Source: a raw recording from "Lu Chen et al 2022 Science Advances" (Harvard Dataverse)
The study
Six head-fixed mice were imaged with a miniscope and a behaviour camera while air, heat or von Frey stimuli were applied to the face, with whiskers full or removed; the authors' code scores stimuli, whisking and wiping. Other mice were recorded by fibre photometry.

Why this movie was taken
It is one session of that set: awake C57 mouse c2h6 on a wheel, whiskers trimmed off, poked on the whisker pad with a noxious hand-held 0.4 g von Frey filament (under 1 s, every 20-30 s). Stimulus times were not deposited; the tool or a fingertip may enter the camera view. One-photon imaging of synapsin-GCaMP6f (calcium) in layer 2/3 of barrel cortex, around the C2 barrel. Large left: smoothed local dF/F, broad background changes subtracted, black = each pixel's 30th percentile, white = +4.4%; vessel outlines can come from motion or blood volume. Top right: raw fluorescence, half size. Bottom right: mouse camera; whisk cycles not resolved. 160 frames, 0.2 s each (mean of 4), 117.0-149.0 s of a 22-min recording, not chosen for content. Brain panels rigidly motion-corrected, contrast fixed. Camera sync approximate; sub-second lags unreliable. Pixel size unknown.

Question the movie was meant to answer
Does calcium activity in barrel cortex change around facial pokes or the mouse's own movements, and if so, where and when?

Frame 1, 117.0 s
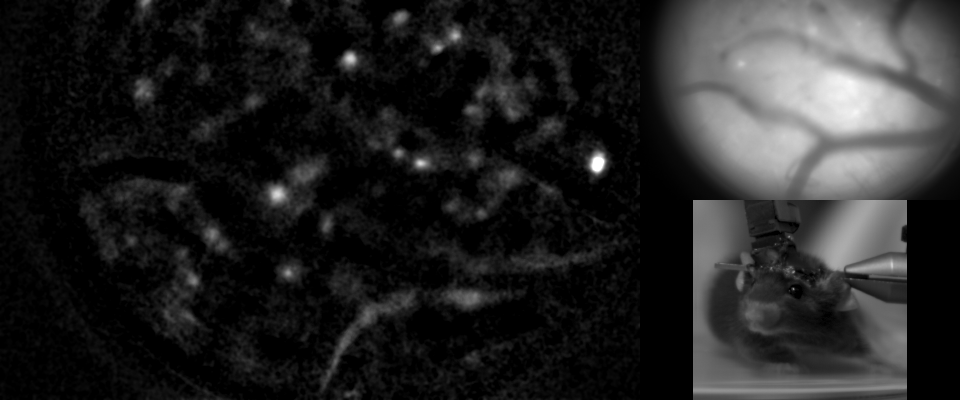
Layer 2/3 neurons of the mouse's barrel cortex are firing sparsely here, with no poke under way. Known wiring carries touch and noxious signals from the whisker pad through trigeminal afferents, the brainstem and the thalamus to the opposite barrel cortex, where layer 4 drives layer 2/3. Those cells also receive motor and arousal-related input, so whisking, face movement or running could excite them without any poke. When a neuron spikes, calcium enters and GCaMP6f brightens, then fades over a few hundred milliseconds, so each bright spot reports recent firing rather than single spikes.

A handful of compact, soma-like spots stand well above their own baselines, the strongest near one edge of the field, among many silent neighbours. That scatter fits the sparse ongoing firing known in awake layer 2/3. Fainter patches are probably out-of-focus cells and neuropil, while the curved bands follow the large surface vessels and more likely reflect blood volume or brain motion than spiking.

The mouse sits head-fixed with its eye open, its trimmed pad free of filament or fingertip; one frame cannot show whether it is moving. The test is whether a brief noxious poke, or the animal's own movement, recruits more cells, and which ones.

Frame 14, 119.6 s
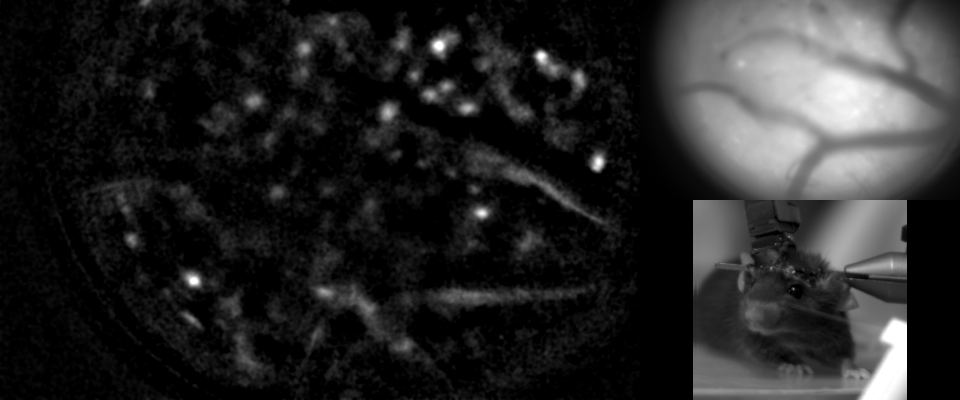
The layer 2/3 population is changing which cells are active while the mouse steps on the wheel, and much of this turnover precedes the filament's approach. Two neurons bright at the start fade within about a second. Others rise between 117.4 and 118.8 s, including one between the large vessels that peaks near 118.2 s and then declines. Rises and falls over this time fit brief spike bursts outlasted by GCaMP6f's decay.

The paws and trunk shift repeatedly through this period, so locomotor, arousal or facial-movement input could be driving some of these cells, though ongoing activity could too.

The white handle enters from 118.8 s, and by 119.6 s a thin line, probably the filament, reaches toward the muzzle; contact is not certain. A few more cells brighten together beyond the upper vessel at that moment. They may be an early touch response, but running is an equally good explanation. The sharpened vessel outlines suggest brain motion or blood-volume change, not spiking.

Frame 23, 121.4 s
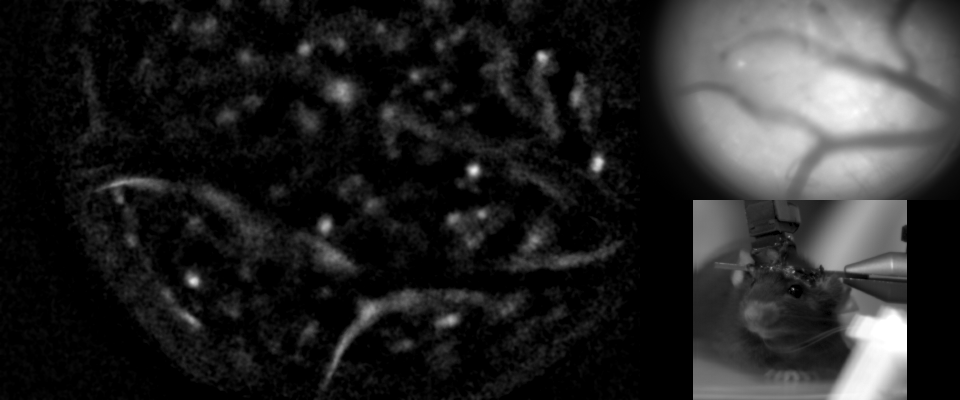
The layer 2/3 population keeps exchanging active cells, and the first likely poke of this segment arrives only at its end, with a field-wide brightening starting beside it. From 119.6 to 121.0 s the filament stays nearly straight with its tip beside the muzzle, so light contact is possible but full force is unlikely. By 121.2 s the handle has swung forward and the filament bows, and it is still bowed at 121.4 s, as von Frey fibres do when they buckle at their calibrated force against skin.

The neurons beyond the upper vessel that brightened together dim over one to two seconds, a decline that starts before the filament bends. Between the large vessels, a loose group brightens from about 120.2 s, and two compact cells rise from about 120.8 s, still before the bend. Stepping, arousal or light touch could drive them.

Few new compact cells switch on with the bend, but raw fluorescence of the tissue between vessels climbs about 2.5% from 120.8 to 121.4 s. The local activity map subtracts such broad changes, so it cannot rule out a population-wide or neuropil response. The lower vessel's outline brightens in step as its branch narrows by a few per cent; less absorption by blood could add to the rise.

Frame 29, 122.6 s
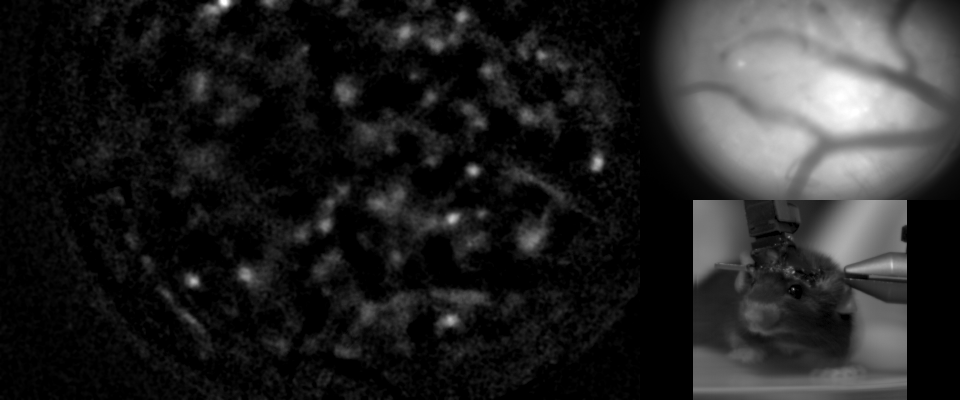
Layer 2/3 tissue brightens broadly within about half a second of the likely poke, although few new compact cells switch on. Raw fluorescence between the vessels peaks at 121.8 s, nearly 4% above its level at 120.8 s, and is almost back down by 122.6 s. A patch at the upper margin stands out, jumping about 8% between 121.2 and 121.8 s; it lies away from the large vessels, so neuropil and cells activated together explain it better than blood. Its timing suits a touch or nociceptive response, but the mouse is moving too.

The filament and handle are gone by 121.6 s, which fits a brief poke. The mouse then repositions its trunk and forepaws repeatedly, with another clear posture change at 122.6 s; no paw clearly wipes the face. Locomotor or arousal input could therefore contribute.

Distinct active cells become fewer by 122.2 to 122.6 s, even as a neuron near the lower edge of the field brightens gradually from about 121.8 s beside a steadily bright neighbour. By 122.4 to 122.6 s the broad signal has narrowed to a diffuse patch between and across the large vessels. The bright vessel outlines fade as the lower vessel's branch stops being narrowed, so part of the brightening may come from reduced absorption by blood.

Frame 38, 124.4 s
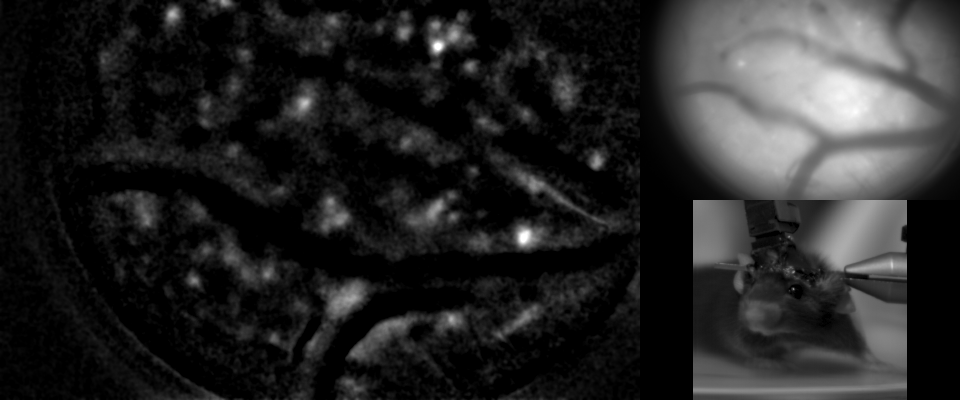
Layer 2/3 activity now concentrates in local groups while the lower vessel dilates. By 123.0 s, a tight cluster of neurons beyond the upper vessel brightens together. It stays strong until about 123.8 s, then mostly fades, leaving one bright cell. Just above the lower vessel, a broad glow sharpens into a compact neuron that peaks near 124.2 s, while the diffuse patches between the vessels weaken and a small group there stands out. Around 122.8 to 123.6 s about twice as many cells rise as is usual here (21 of 224 tracked spots, against a typical 10).

These rises come about 1.5 to 3 s after the filament bent, with no tool in view, so they are too late for a simple direct touch response. The mouse keeps stepping and shifting its forepaws and trunk, making locomotor or arousal input a likelier drive; lingering nociceptive effects remain possible.

The lower vessel and its branch darken progressively from 123.0 s because they widen: by 124.4 s the branch is roughly 15% broader than usual and the main vessel 5 to 9%, while the upper vessel hardly changes and the brain barely shifts sideways. Dilation of this kind follows neural activity and running (PMC7556878). The glows hugging the dark branch and junction are mostly by-products of background subtraction, since raw fluorescence there falls 2 to 4% below its typical level.

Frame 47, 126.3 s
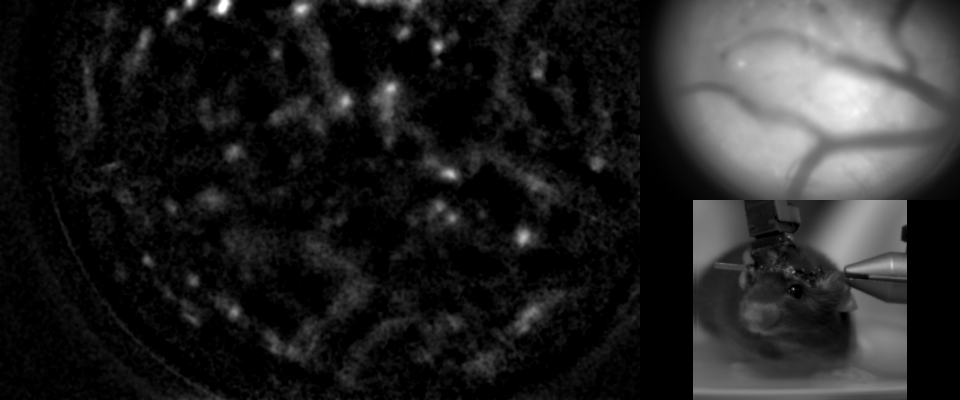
Layer 2/3 activity passes to different cells nearly five seconds after the likely poke, with no tool in view, so movement, arousal or ongoing activity explains it better than touch. The tight group between the large vessels weakens steadily from about 125.1 s and is faint by 126.3 s. Meanwhile a short row of neurons nearer the upper vessel stands out by 125.5 s. One of them stays bright at 126.3 s, joined by a new neighbour and by another compact cell farther along. A neuron just above the lower vessel stays bright throughout, which suggests sustained or repeated firing.

The mouse keeps stepping, then rounds its trunk into a hunched posture by 126.3 s. The lower vessel and its branch reach their widest near 125 s, about 17% above usual for the branch, and have narrowed most of the way back by 126.3 s, so their dark outlines largely vanish. A rise and fall over three to four seconds is what activity- or movement-evoked dilation would produce. The glow at the vessel junction fades along with the dark outlines, as expected if it was mainly the contrast against a swollen vessel rather than firing.

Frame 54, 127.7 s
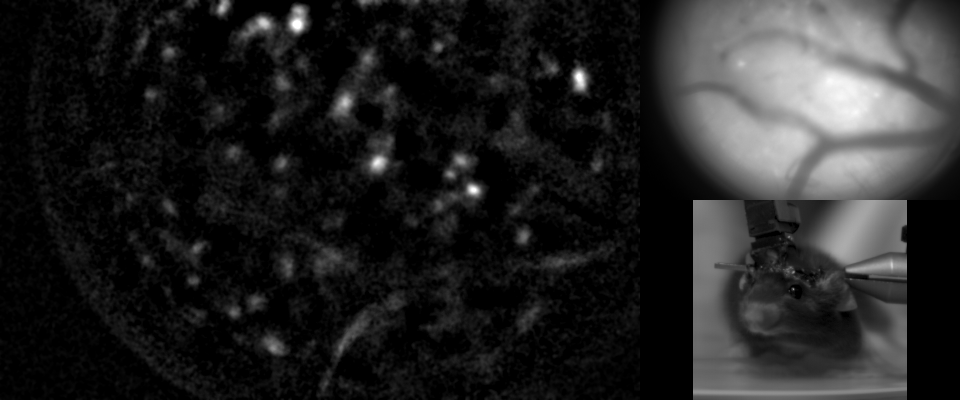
Layer 2/3 activity keeps passing between individual neurons more than five seconds after the likely poke, with no tool in view and no wipe, so direct touch is an unlikely drive. Between the large vessels, one neuron brightens from about 126.7 s. Another rises by 127.1 s while its bright neighbour fades, and cells near the upper vessel stay in place, so this looks like a change in firing rather than a shift of the brain. Beyond the upper vessel, a compact cell climbs at 127.1 s and stays bright, suggesting sustained or repeated spiking. The long-active neuron just above the lower vessel finally dims.

The mouse stretches its trunk between 126.5 and 127.3 s, then swings into a rounded posture, so locomotor or arousal input could contribute, though ongoing activity could produce the same turnover.

The lower vessel and its branch brighten during the stretch, when the branch is about 3 to 4% narrower than usual, and fade as it widens again. The dilation of the previous seconds has therefore undershot slightly: less blood absorbs less light. The compact cells rise on a different schedule, which makes them more credible as spiking.

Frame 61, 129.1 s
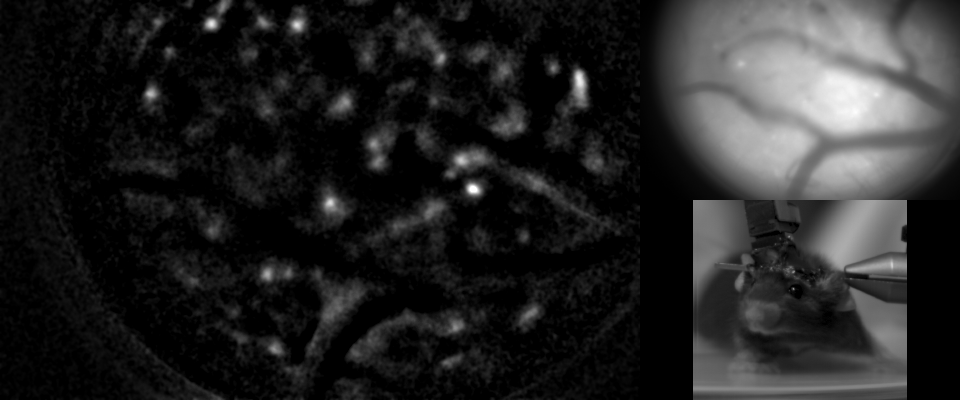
Layer 2/3 firing keeps moving between individual neurons, now more than seven seconds after the likely poke. With no tool in view and no wipe, movement, arousal or ongoing activity remains the likelier drive. Between the large vessels, a neuron brightens beside an already active one at 128.1 s, and both dim by 129.1 s. Another, nearer the lower vessel, is faint at 128.3 s and strong by 128.7 s, while a cell close to the upper vessel stays bright and in place throughout, suggesting sustained or repeated spiking.

The mouse swings its trunk out to one side by 128.1 to 128.3 s, then draws it partly back and steps with its forepaws. From 128.7 s the lower vessel and its branch darken as they widen, the branch reaching about 7% above usual by 129.1 s. No poke is near, so movement or arousal alone can evidently accompany dilation here; in other awake mice, running dilates surface arteries of somatosensory cortex (PMC7556878). The darkening vessels also make nearby tissue look brighter by contrast, so the diffuse patches that emerge beyond the upper vessel at the same time are weak evidence of recruitment.

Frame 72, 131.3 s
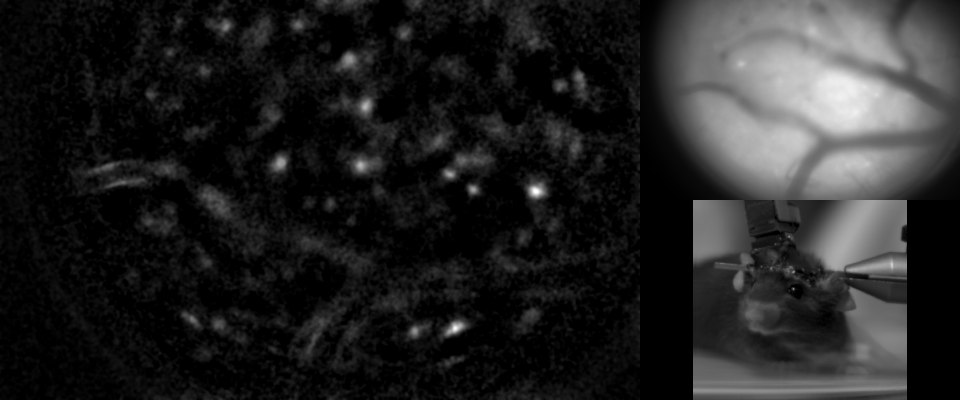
Layer 2/3 firing is still being handed between individual neurons nearly ten seconds after the likely poke. With no tool in view and no wipe, this is probably ongoing or movement-related activity. Beside the upper vessel, the long-active neuron dims from about 129.9 s as its close neighbour peaks, and that neighbour then declines too. A third neuron farther along climbs from 129.9 s, is strongest near 130.9 s and remains bright. It sits on the vessel's bright flank but outlasts it, so spiking explains it better than vessel contrast.

Several compact cells between the large vessels, and one at the upper vessel's margin, emerge by 130.9 s, followed by another beyond that vessel at 131.3 s.

The mouse steps with its forepaws, rounds its trunk by 130.9 s and then stretches out. The lower vessel and its branch lose their dark outlines over the same period as the branch narrows from about 9% above its usual width near 129.6 s back to normal. The brain barely shifts sideways, so this looks like recovery from a dilation, and the later compact cells are credible; locomotor or arousal input could recruit them.

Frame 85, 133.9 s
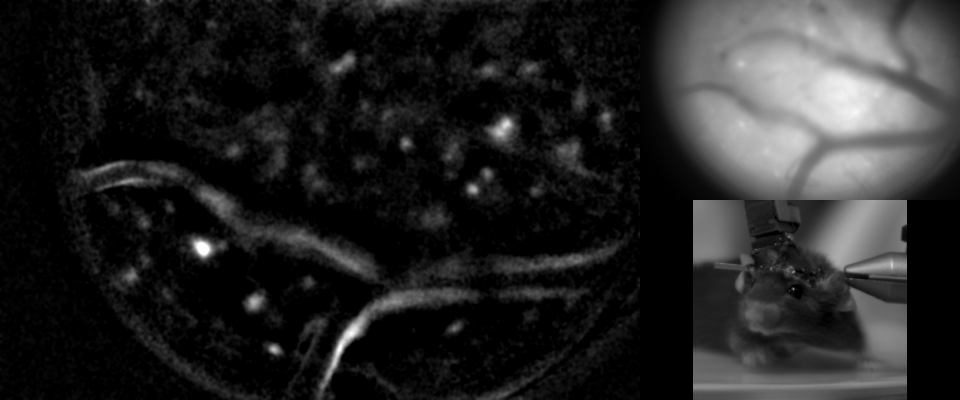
Layer 2/3 firing shifts across the lower vessel, about 12 s after the likely poke and with no tool in view or clear wipe. On its far side, one neuron strengthens from 132.7 s and is among the brightest cells by 133.5 s. Two compact neighbours join at 133.1 and 133.5 s, perhaps through shared local or movement-related input.

Beside the upper vessel, a cell rises from 132.1 s and stays strong until 133.5 s, while one between the vessels peaks around 132.1 to 132.7 s and then fades. These staggered time courses fit separate spike bursts rather than one shared image shift.

From 133.3 s raw tissue fluorescence starts to climb, nearly 3% by 133.9 s, although nothing touches the face. Broad brightening is therefore not specific to pokes.

The lower vessel and its branch brighten by 132.1 s and stay bright while the mouse alternates between compact and stretched postures, so no single posture sets their appearance. The branch is about 5% narrower than usual at first and 9% narrower by 133.9 s: with less blood in the path, less light is absorbed, which could also lift the raw signal.

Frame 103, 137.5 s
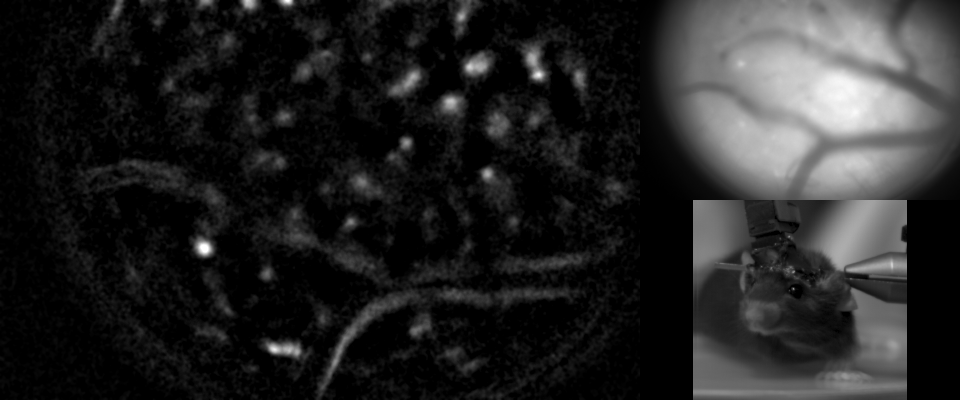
Layer 2/3 activity now builds into a loose group of neurons on both sides of the upper vessel, about 14 to 16 s after the likely poke. No tool is in view and there is no clear wipe, so a touch response is unlikely. The build-up opens with broad tissue brightening that peaks near 134.5 s and is strongest around and beyond the upper vessel, then holds. Between the vessels, one neuron strengthens from 134.5 s and is brightest around 135.1 to 135.7 s as its close neighbour dims. By 135.7 s another cell below the upper vessel and two spots beyond it are bright. A third beyond it appears at 136.3 s and peaks near 136.9 s, followed by a pair farther along at 137.5 s.

The mouse rounds and stretches its trunk and steps repeatedly, so locomotor or arousal input may recruit these cells. The lower vessel's outline fades by 135.1 s as its narrowed branch widens back toward normal, a change in blood volume rather than focus, and it partly returns later. The cells' staggered peaks follow neither change, which favours spiking.

Across the lower vessel, one neuron stays bright throughout, suggesting sustained or repeated firing. One neighbour fades, while another strengthens and broadens, perhaps as an adjacent cell joins it.

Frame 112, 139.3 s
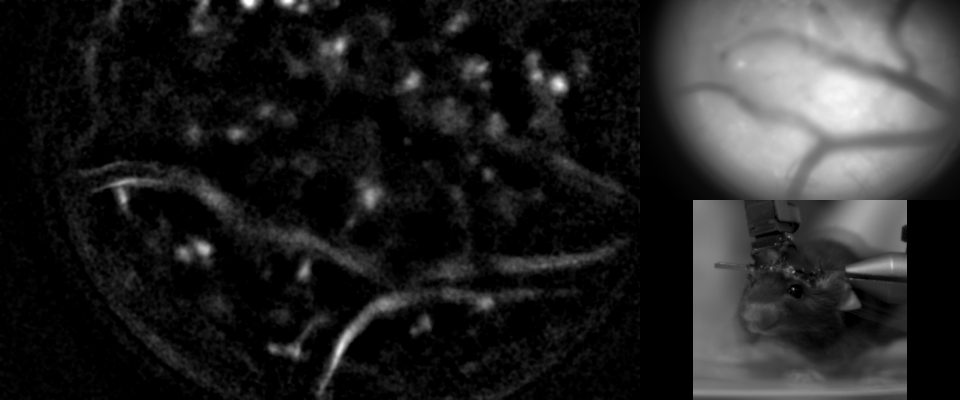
Layer 2/3 firing passes to a new set of neurons 16 to 18 s after the likely poke. The cells grouped around the upper vessel stay bright through 138.1 to 138.3 s, when the lower vessel's outlines almost vanish, which strengthens the case that they are spiking. Most then weaken. By 139.1 s a cell beside the fading pair beyond the upper vessel is strong, and one between the vessels brightens, followed by another at 139.3 s.

The mouse steps and stretches, then swings its trunk quickly to the opposite side at 139.1 to 139.3 s, and a faint blur near the ear at 139.3 s may already be the approaching filament. Locomotor or arousal input could drive these last rises. The lower vessel's outline brightens again during the swing as its branch narrows by about 6%, so vessel calibre, rather than the cells, explains that line.

Across the lower vessel, the long-active neuron finally dims from 138.7 s as a close neighbour appears. The broadened signal nearby also fades and joins a fine vessel-like line, so its earlier widening may have been partly a vessel edge rather than a second cell.

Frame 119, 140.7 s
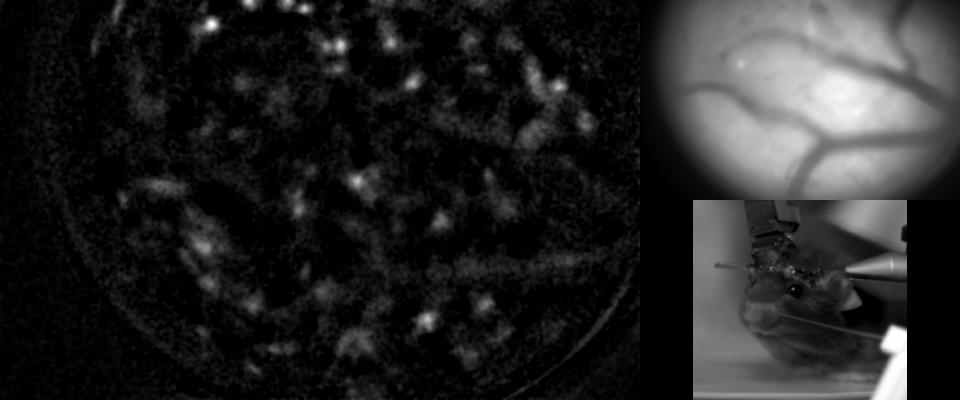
Layer 2/3 firing is being redistributed as a second filament approaches, but the mouse's movement comes first. The trunk swings through 139.9 s and is arched behind the head by 140.3 s. The filament lies below the ear by 139.5 s and reaches the face by 140.1 s. From 140.3 to 140.7 s it stays straight with its tip beside the whisker pad: light contact is possible, but no buckling shows full force.

Beyond the upper vessel, a neuron near the field's edge rises by 140.3 s, and an active cell gains close neighbours from 139.7 s, before the tip rests at the pad. By 140.7 s several spots emerge across the lower vessel, and one beside its branch strengthens. Early touch input could contribute, as could running or arousal.

At 140.3 s the field margin and a side vessel flare for a single frame, which fits a brief jerk of the brain. The branch outline then vanishes for another reason: the branch, about 6% narrow at 139.9 s, widens back to its usual calibre by 140.7 s. The spots across the lower vessel also brighten in raw fluorescence, so they are not just revealed by that change.

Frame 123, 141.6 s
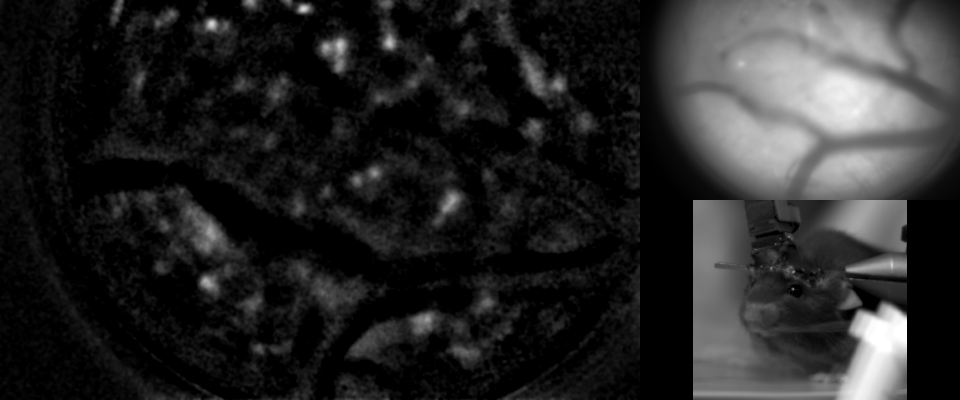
A second likely poke reaches the whisker pad only at the end of this interval, so the layer 2/3 changes before it need another drive or light touch. The filament stays straight with its tip at the pad through 141.2 s. The handle starts to move at 141.4 s, and by 141.6 s it has swung toward the face and the filament is smeared along the lower muzzle, which fits buckling or slipping at contact.

Between the large vessels, one neuron strengthens from 141.2 s and is brightest at 141.6 s, while a cell gains a close neighbour as it dims. Just beyond the upper vessel, a neuron begins to brighten at about 141.4 s, as the handle moves. Farther beyond that vessel, one cell fades and a tight cluster intensifies at 141.6 s, perhaps early touch input.

The lower vessel and its branch darken from about 140.9 s because they dilate: by 141.6 s the branch is about 8% wider than usual, and raw tissue fluorescence has dropped nearly 3% since 140.7 s. The widening starts before the handle advances, so the poke did not begin it; the preceding trunk swing, arousal or light contact by the resting filament may have. The glows at the junction and below the branch are by-products of subtracting the darkened vessels, but the patch across the lower vessel stays bright in raw fluorescence and probably holds active cells.

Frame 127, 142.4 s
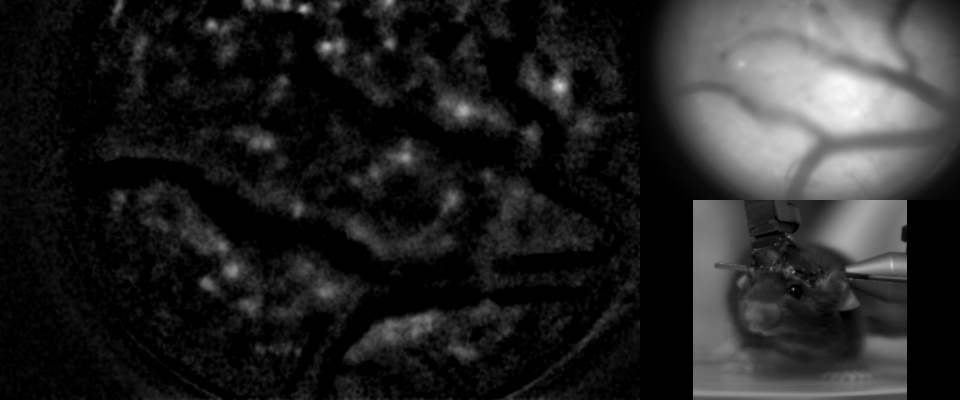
The brief second poke ends, and layer 2/3 tissue beside the side vessel brightens within about half a second, close to the timing expected of a sensory response. At 141.8 s the filament is straight again with its tip at the whisker pad and the handle pulling back; by 142.0 s only a blur of it is leaving. Raw fluorescence over the whole field bottoms out at 141.8 s. A broad patch around the side vessel recovers first, rising about 7% between 141.8 and 142.2 s. A neuron there that was already active before the poke brightens again from 142.0 s. Just beyond the upper vessel, the cell that began to rise near 141.4 s becomes strong by 142.0 s, and one between the vessels and one across the lower vessel join by 142.4 s.

The tight cluster that brightened at 141.6 s instead fades from 142.0 s, so any response is selective.

The mouse swings its trunk and ends hunched, without wiping, so flinch, locomotor or arousal input could also recruit these cells. The lower vessel's branch is widest at about 142.0 s, 11% above usual, and the upper and side vessels darken without widening clearly. Their dark edges exaggerate contrast nearby, but both neurons also brighten in raw fluorescence.

